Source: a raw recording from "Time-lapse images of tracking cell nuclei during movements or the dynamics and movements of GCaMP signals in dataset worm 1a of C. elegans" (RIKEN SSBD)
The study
The deposit collects 3D time-lapse recordings of C. elegans for tracking cell nuclei during movement and following GCaMP signals. The other movie here is worm 2 (strain AML14).

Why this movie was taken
It is one recording of that collection, not chosen for any event. A live worm, strain KDK54165, is shown in one grey channel, the calcium indicator GCaMP, brighter when calcium rises; brightness also depends on expression, depth and bleaching, and may include autofluorescence. The round spots are inferred to be neuronal nuclei, probably in the head; the record names no cells or body region. Each frame is a maximum projection of 21 slices 1.5 µm apart, so cells at different depths can overlap. 240 frames, 1.015 s apart, 0 to 242.6 s; about 0.32 µm per pixel. Slices were probably registered by the depositors, which may hide some motion. Contrast is fixed, with gamma 0.55, clipping the brightest pixels; no bleaching correction was added. No stimulus or treatment is recorded; stage, orientation, mounting and anaesthesia are unknown.

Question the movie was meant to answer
Can individual spots be followed through time, and do their positions or GCaMP brightness change, together or independently?

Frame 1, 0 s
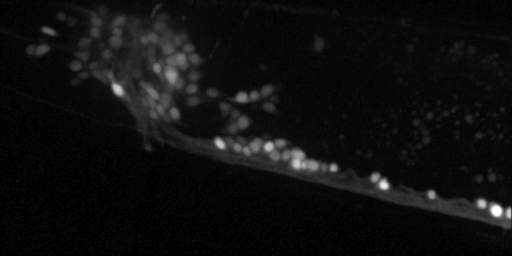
This looks like the front of the worm's nervous system, seen from the side, with GCaMP in many neurons. Cell bodies crowd around a paler band of fibres, probably the nerve ring, the main synaptic neuropil encircling the pharynx. Its fibres converge ventrally and run backward as the ventral nerve cord. The dense row of cells where the cord begins is probably the retrovesicular ganglion, and the spaced cells farther back are probably motor neurons. The fine speckle in the body behind the head is probably intestinal granule autofluorescence, not neuronal calcium.

In other work, sensory neurons and interneurons converge in the ring, and command interneurons drive cord motor neurons for forward or backward movement. Most of these neurons signal with graded potentials; calcium enters through voltage-gated channels, so GCaMP reports depolarisation over about seconds. Whole-brain recordings show groups of neurons switching together, even in immobilised worms. This recording can show whether such coordinated or independent changes occur here without a known stimulus.

At the start, a cell beside the ring, one at the front of the ventral row and several cord cells far outshine dimmer neighbours. They may hold high calcium or simply more indicator; only change over time can separate these. The faint fibres show that some indicator also fills processes.

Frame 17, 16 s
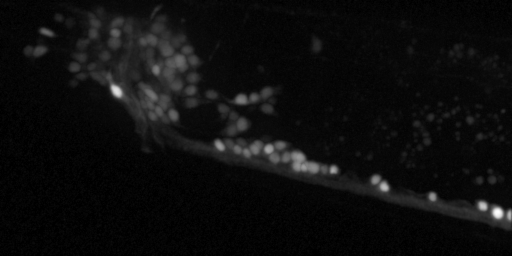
A few neurons are losing calcium while most of their neighbours hold steady. The clearest is a cell in the cluster just behind the ring: it outshone its surroundings at 0 s, faded mostly over the first 5 to 8 s, and now matches the dim cells around it. The front cell of the ventral row falls more gradually, as do one or two cells farther along that row and, mainly after 12 s, one in the cord. At least part of their initial brightness was therefore probably calcium, not just extra indicator. The bright cell beside the ring instead gains about a fifth by 14 s, and a cell in front of the ring seems slightly brighter, so uniform bleaching cannot explain the pattern.

These neurons are probably repolarising, closing calcium channels while pumps clear calcium. The cord fibres dim with them, losing roughly a third of their light between 11 and 16 s, and a faint process ventral to the head disappears. Gut granules keep their brightness and sharpness, so falling axonal calcium is likelier than a depth shift. The overlapping declines hint at a shared circuit, but one episode cannot establish coupling. The cells shift less than a micrometre, so they remain followable.

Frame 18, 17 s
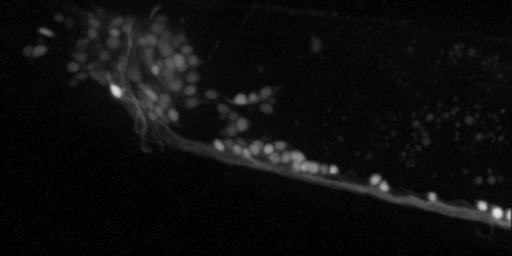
The network begins to change state in this second, and its axons show it before most cell bodies do. The cord fibres roughly double in brightness from one frame to the next, and fibres in the ring and where they converge ventrally stand out with them. Fine processes emerge too, including a faint loop ventral to the cord at its posterior end. The new light lies in a narrow band along the middle of the cord, while the cord's ventral margin darkens.

A roll or depth shift could in principle bring new fibres into view. But cells, gut granules and nose all stay within about 0.3 µm of where they were, and the granules are no sharper or softer. A rapid calcium rise in a particular set of axons explains the change better. In other work, the command interneurons AVA, AVB and PVC run axons along the ventral cord to motor neurons [PMC5780044]; whether these are the axons here is unknown.

Cell bodies join only weakly so far: the front cell of the cord pair brightens while its rear partner and the brightest cord cell dim by 15–20%, and two cells near the ring just start to rise. The bright cell beside the ring stays high.

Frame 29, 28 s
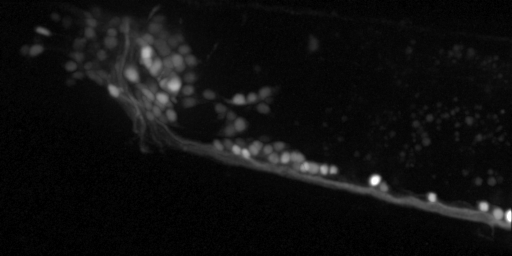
The network is probably switching from one activity state to another. Just behind the ring, one neuron gains calcium within about two seconds of 17 s and stays high, and another close to the ring rises over about four. A large neuron farther back and one ventral to it climb more slowly, until 28 s. Meanwhile the bright cell beside the ring steadily declines.

Along the cord, the front cell of the pair climbs as its rear partner fades, and the formerly brightest cell dims early as its posterior neighbour brightens. The cord's middle fibres peak by about 21 s, at nearly three times their level at 16 s, and then begin a slow decay. Such lasting, opposite changes between neighbours do not fit bleaching or a depth shift. The cord dips at 17 s were probably the start of this switch.

In other worms, interneurons for backward movement and A-type motor neurons activate together while B-type motor neurons fall silent, or the reverse, and reciprocal inhibition between the two subcircuits is thought to stabilise each state [PMC5780044]. These opposed cord cells may be those classes, but without identities or locomotion the direction is unknown.

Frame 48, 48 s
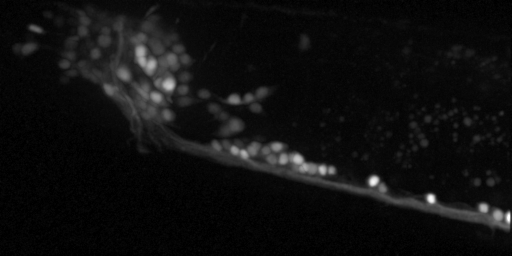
The network is settling into the state it switched to, with a few neurons still adjusting. Just behind the ring, the neuron adjoining the one that rose first gains calcium until about 40 s, after the large neuron has peaked at about 36 s. That delay may reflect slow recruitment through graded synapses or gap junctions, though the pathway is unseen. The bright cell on the ring's ventral edge keeps fading until it nearly matches its dim surroundings. Along the ventral row, two rear-half cells brighten gradually, and the isolated cord cell behind the pair rises late, mainly after 39 s. The pair's front cell eases from its peak but stays high, so much of the new pattern persists.

The head also creeps forward about 2 µm at its most anterior cells, while the posterior cord hardly moves, so the tissue is extending or bending locally. Body-wall muscle may be changing tension, but passive settling is possible; no motor link is shown. At 48 s the tissue jerks forward by about half a micrometre within one second, and some small cells ventrally behind the ring smear. The worm probably twitched while the slices were being collected, so small final dimming there is unreliable.

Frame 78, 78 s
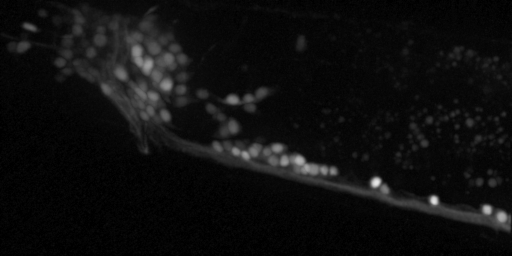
The state reached after the switch is partly relaxing in the head and cord, though its pattern holds. The large neuron behind the ring loses calcium gradually, mostly after 53 s, to little more than half its 48 s level. The bright group nearer the ring and one cell near the rear of the ventral row dim more modestly. The cord pair's front cell and the isolated cell behind it also slip by about 10–20% but remain the brightest cells there. Bleaching may contribute to the modest dimming, but the large neuron fades more than its neighbours, so it is probably repolarising slowly on its own timetable.

The body also keeps lengthening: the foremost cells creep about 2 µm forward and the posterior cord cells about 1 µm backward, carrying one out of view. Falling muscle tension or passive straightening could do this. The small cells behind the ventral ring are sharp again after the twitch at 48 s. Gut granules brighten slowly, so the animal may also be drifting in depth, which could explain a process appearing near the nose by 78 s.

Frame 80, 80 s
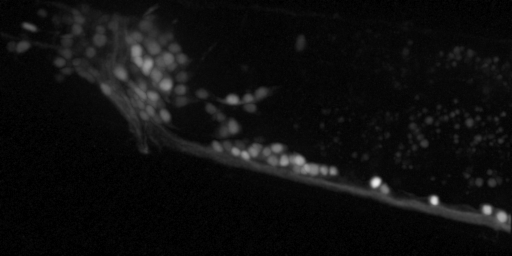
The neurons keep their calcium state through these two seconds, while the head probably makes one small, quickly reversed twitch. At 79 s the foremost cells, ring and cells behind it sit about 0.5–1 µm farther back, while the ventral row sits about 0.6 µm farther forward; by 80 s all have returned. The more posterior cord cells stay put, and groups moving toward each other are not explained by a whole-field shift, although slice registration could distort the distances.

Brief local shortening by body-wall or pharyngeal muscle could do this, with elastic tissue then restoring the shape; the muscle responsible is not visible. The slower lengthening described earlier is therefore interrupted, not reversed.

No neuron brightens or fades lastingly with the twitch, and the bright cord cells stay high. Position can thus change without a detectable GCaMP change, though one sample per second could miss a brief or weak calcium signal.

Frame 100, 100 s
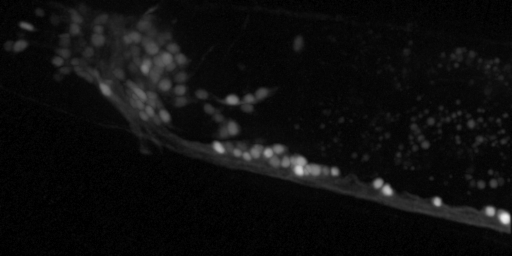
The network probably switches back toward its starting state. It holds until about 93 s; by 97 s, the neurons behind the ring that gained calcium in the earlier switch have dimmed sharply, and by 100 s most are near their neighbours' level. The cell on the ring's ventral edge brightens again. So do the front cell of the ventral row and another cell in its rear half.

Along the cord, the pair's front cell falls as its rear partner rises, reversing their earlier exchange. The isolated cell behind them dims while the rearmost visible cell brightens. This return supports opposed, coordinated groups, perhaps forward and backward circuits, and shows that the earlier dimming was not simply bleaching.

The axons exchange calcium as well. The cord's middle fibres dim from about 92 s, and at about 95 s strands along its dorsal and ventral margins, with a thin process ventral to the head, brighten abruptly. The gut granules and cells do not jump at that moment, so this looks like a second set of axons becoming active rather than a roll. These strands were also visible at the start, in the same state.

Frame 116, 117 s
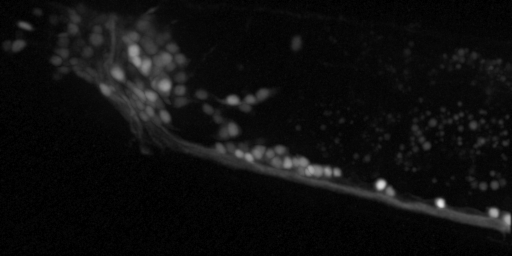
The network switches again, abandoning the state it regained near 97–100 s after about ten seconds. Between 106 and 109 s, one neuron behind the ring and another close to it gain calcium sharply. The neuron adjoining the first follows by 112–114 s, and the large neuron farther back climbs until 117 s. As in the first switch, a fast pair leads and the others follow over several seconds, which suggests fixed circuit relationships with quickly and slowly recruited members.

The opposing group falls: the front cell of the ventral row and a bright rear-half cell fade, as does the ring's ventral-edge cell, more gently. The cord pair's front cell rises while its rear partner dims, and the isolated cell behind them brightens. These groups may serve opposite movement directions.

The cord's middle fibres fade further until 106 s and then double within about a second, and the posterior ventral loop reappears, as at 17 s. They rise no later than the fast cell bodies, while cells and gut granules stay in place. Calcium entering the axons of the newly active neurons probably explains this; the fine processes may simply report it faster than the larger cell bodies.

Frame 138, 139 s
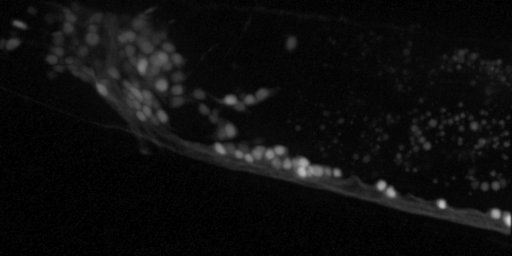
The network switches back again, after holding its state until about 132 s. By 135 s, the neurons behind the ring dim modestly while the cord pair is little changed; by 139 s, the first-rising neuron is nearly as dim as its neighbours. The large neuron and one nearer the ring retain more calcium, so members repolarise at different rates.

By 139 s the opposing group gains calcium: the front cell of the ventral row and a rear-half cell brighten, and the cord pair's rear partner rises as its front cell falls. This state lasted under 30 s, against roughly 75 s before, so the alternation has no fixed period. Mutual inhibition between command circuits could produce such variable switching.

The cord's middle fibres dim from about 132 s, with the cell bodies, and by 137 s the marginal strands and the thin ventral process brighten again, as at 97 s. The same strands in the same places on each return favour a second set of axons gaining calcium over a repeated roll of the body. The foremost cells move about 2 µm forward over the whole interval, at the slow pace of the earlier creep and with no step at the switch.

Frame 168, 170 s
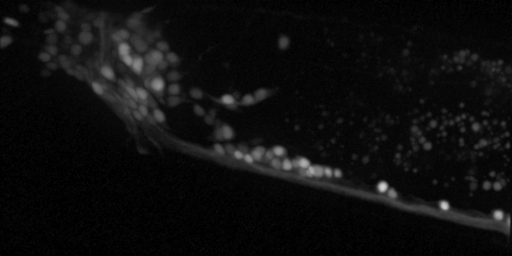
The network switches a third time to the state with active neurons behind the ring, leaving the opposing state after a dozen seconds or so. Between 144 and 149 s, the first-rising neuron and the one close to the ring gain calcium; the adjoining neuron follows by 154 s, and the large neuron climbs until about 164 s. The repeated lead of the fast pair strengthens the case for a fixed recruitment sequence.

The front cell of the ventral row and its bright rear-half cell fade by 149 s, and the ring's ventral-edge cell more gradually. The cord pair's front cell rises as its rear partner falls, and the isolated cell behind brightens. The new state then persists, so the two states seem unequally stable, though few cycles are available.

The cord's middle fibres brighten from about 147 s, doubling within two seconds, so axonal calcium again rises with or just ahead of the cell bodies. The foremost cells creep forward only about 2 µm overall, while posterior cord cells move up to 1 µm backward. The creep has no step at the switch, so slow relaxation of muscle or tissue is possible, but neither is measured.

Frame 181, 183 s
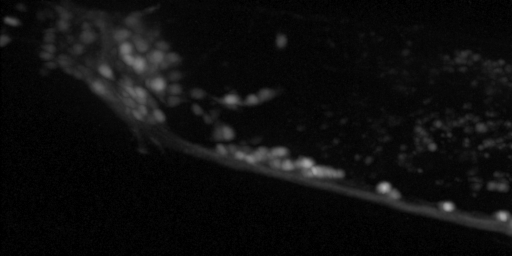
The neurons keep the state they entered around 144–149 s for at least another ten seconds, and then the body moves abruptly. Through 181 s, the active cells behind the ring and the cord pair's bright front cell hold their calcium, with at most a slight fading of the large neuron.

At 183 s, the cord cells and gut sit about 1 µm farther back, as do the small cells behind the ring, while the ring and foremost cells move a little over half as far. This uneven displacement suggests local stretching on top of a backward jerk, perhaps as muscle tension changes. Ventral-row nuclei and gut granules alike look elongated or doubled along the body, so the animal probably moved while the slices were being collected.

That smearing spreads each cell's light, so the general dimming is not evidence of calcium loss. The pair's front cell still outshines its rear partner, so no reversal is evident. The movement could accompany a coming switch, or be an isolated twitch like that at 79 s.

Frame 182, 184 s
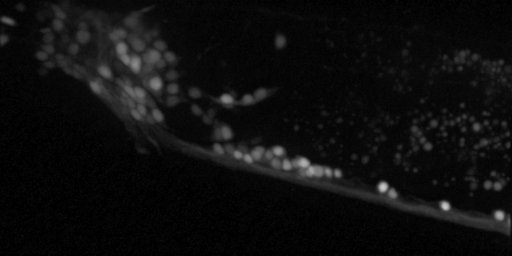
The network shows the first sign of leaving its state as the tissue recoils from the twitch. Nuclei and gut granules are compact again, and the cord pair's front cell has regained its full brightness, confirming that most of the dimming at 183 s was smearing. But the first-rising neuron behind the ring and its fast companion stay about 15% dimmer than at 182 s, the large neuron fades slightly, and the cord's middle fibres are dimmer too. These neurons have probably begun to lose calcium, although the overall pattern is unchanged: the active cells still outshine their neighbours and the pair's front cell far outshines its rear partner.

Every region springs back by about 0.6–1.2 µm and lies within about 0.3 µm of its place before the twitch, so the head returns to its earlier shape. Elastic recoil of the cuticle and tissue after a brief change in muscle tension probably explains this, but no muscle is visible. Unlike the twitch at 79 s, this one coincides with early calcium decline. Whether it is a motor sign of a switch or chance cannot be told from a single case.

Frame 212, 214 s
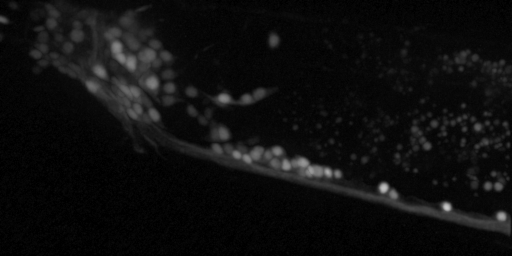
The network makes a complete round trip: the state that was weakening at the twitch gives way within about five seconds, then returns. By 189 s, the first-rising neuron, its adjoining partner and the cell close to the ring have lost calcium, while the large neuron falls more slowly. The front cell of the ventral row brightens, peaking near 194 s, when the cord pair's rear partner also outshines its front cell. One bright neuron beside the fading group stays high, so not every cell joins.

By 199 s, the first-rising neuron is climbing again; its partner follows by 204 s, and the large neuron is well up by about 209 s and still rising slowly, repeating the lead of the fast cells. The opposing state again lasts only about 12–14 s, while the other varies from under 30 to about 75 s, perhaps because fatigue or feedback limits the brief one.

Axonal calcium follows the same exchange: the cord's marginal strands and the thin ventral process brighten near 188 s, and its middle fibres again near 198 s. The head creeps only about 2 µm forward throughout. The twitch at 183 s may have been an early motor sign of this switch, or coincidence.

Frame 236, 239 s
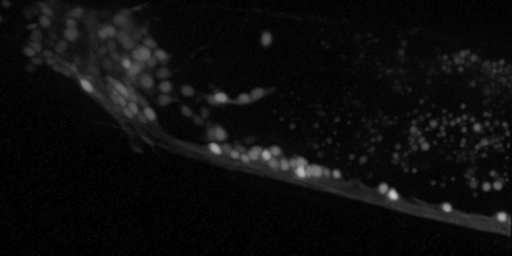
The network switches again to the opposing state, and this time holds it. Between 222 and 226 s, the first-rising neuron, its partner and the cell close to the ring lose much of their calcium. The large neuron, as before, fades more slowly, to 234 s or later. The front and rear-half cells of the ventral row brighten by 230 s, and the ring's ventral-edge cell climbs later, from about 230 s. The cord pair is nearly even at 226 s, and its rear partner leads by 230 s. A compact neuron stays bright beside the fading group, perhaps partly unmasked as overlapping cells dim.

This state has already lasted about 13 s, and the opening one persisted longer, so it has no fixed ten-second limit.

The cord's middle fibres dim and its marginal strands and the thin ventral process brighten by about 226 s, as the axons exchange calcium with the switch. The head creeps about 2 µm forward steadily through it while the posterior cord barely moves. Slow lengthening thus probably follows tissue relaxation rather than either neural state.

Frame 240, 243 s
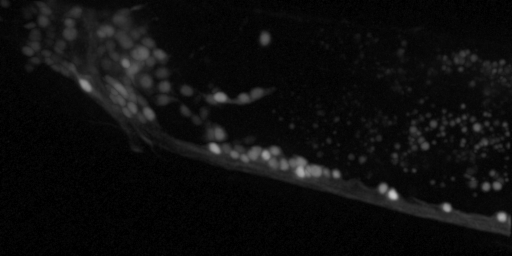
The network stays in the opposing state to the end of the recording. The ring's ventral-edge cell, the front and rear-half cells of the ventral row and the cord pair's rear partner stay bright, while the neurons behind the ring that faded earlier do not recover. Small dimming in a few cells is too slight to count as a change of state. This visit has now lasted about 17 s, longer than the three brief ones, and its full length is unknown because the movie ends first.

The cells around and behind the ring creep forward by about a third of a micrometre while the posterior cord stays put, so the slow lengthening goes on without a switch.

Over the whole recording, most neurons can be followed and opposed groups exchange calcium repeatedly, in cell bodies and in separate sets of cord axons. Slow creep continues through both states, and the 79 s twitch passes without a switch, so movement and calcium are largely independent. Opposed locomotor circuits remain the likely explanation, though unproven without cell identities or behaviour.

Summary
The nervous system in this worm's head and anterior cord alternates between two calcium patterns, probably opposed motor circuits. In one, several neurons behind the nerve ring are active together with the front cell of a ventral cord pair. In the other, these fall while the ring's ventral-edge cell, the front of the ventral row and the pair's rear cell rise.

The recording opens in the second pattern and changes pattern eight times: about 17–28, 93–100, 106–117, 132–139, 144–154, 184–189, 194–204 and 222–230 s. It ends in the second pattern. Visits to the first lasted from under 30 to about 75 s; three to the second lasted about 12–14 s, but the last at least 17. A fast pair of neurons led every entry to the first pattern. Successive peaks of the neurons behind the ring weakened, more than steadier cells dimmed, so bleaching alone may not explain it.

The tissue meanwhile lengthened slowly, and twitched at 79 and 183 s and more faintly at 48 s. In other worms, opposed command circuits and motor neuron classes drive forward and backward movement [PMC5780044], but here neither identity nor behaviour was recorded.

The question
The movie answers this partly. Most neurons can be followed by their neighbours, although some leave the field, crowded cells overlap in projection, and movement during slice collection smears nuclei at 183 s.

Position and GCaMP both change. The cord pair shows calcium best: its rear cell leads at 0 and 243 s, its front cell at 48, 117 and 183 s. Opposite changes in adjacent cells exclude simple bleaching or focus drift.

The two are largely independent: the 79 s twitch brought no lasting calcium change, slow creep spans both patterns, and no sudden displacement marks the moment when cord fibres change brightness. The one possible link is the 183 s twitch, when the active neurons were starting to fade; one case cannot show a connection. One-second sampling leaves finer order and causality unresolved.

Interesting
1. The cord's axons change with neural state. At each entry to the first pattern, fibres along its middle double in brightness within one to two seconds, no later than the fastest cell bodies. At each return, these fade and strands at the cord's margins, with a thin process ventral to the head, brighten for several seconds. Cells and gut granules barely move, so I am fairly confident this is calcium in two sets of axons rather than a roll; which neurons own them is unknown. A calcium-insensitive red marker and identified single-cell labels would test this.

2. In four entries to the first pattern, two fast neurons rise nearly together, and the adjoining and large neurons follow, reaching half their rise within seconds. The slower ones change their finishing order: the large neuron peaked before the adjoining one in the first entry but later in the third and fourth. This could reflect fixed coupling or different membrane and indicator kinetics. I am confident of the fast lead, less so of the rest. NeuroPAL identification, faster imaging, and gap-junction or synaptic mutants could test it.

3. An isolated bright body dorsal and posterior to the ring moves forward about 17 µm, keeping pace with the foremost cells while these remain in view, against about 11 µm for the ring's ventral-edge cell. Ventral-row cells move under 3 µm and the rear cord up to 6 µm backward. Tissues may be shearing as the body bends or extends, or this may be a non-neuronal structure. It and the gut granules also brighten steadily, so a slow depth drift is likely. The displacement is clear, its identity uncertain. Three-dimensional tracking with tissue-specific markers would help.

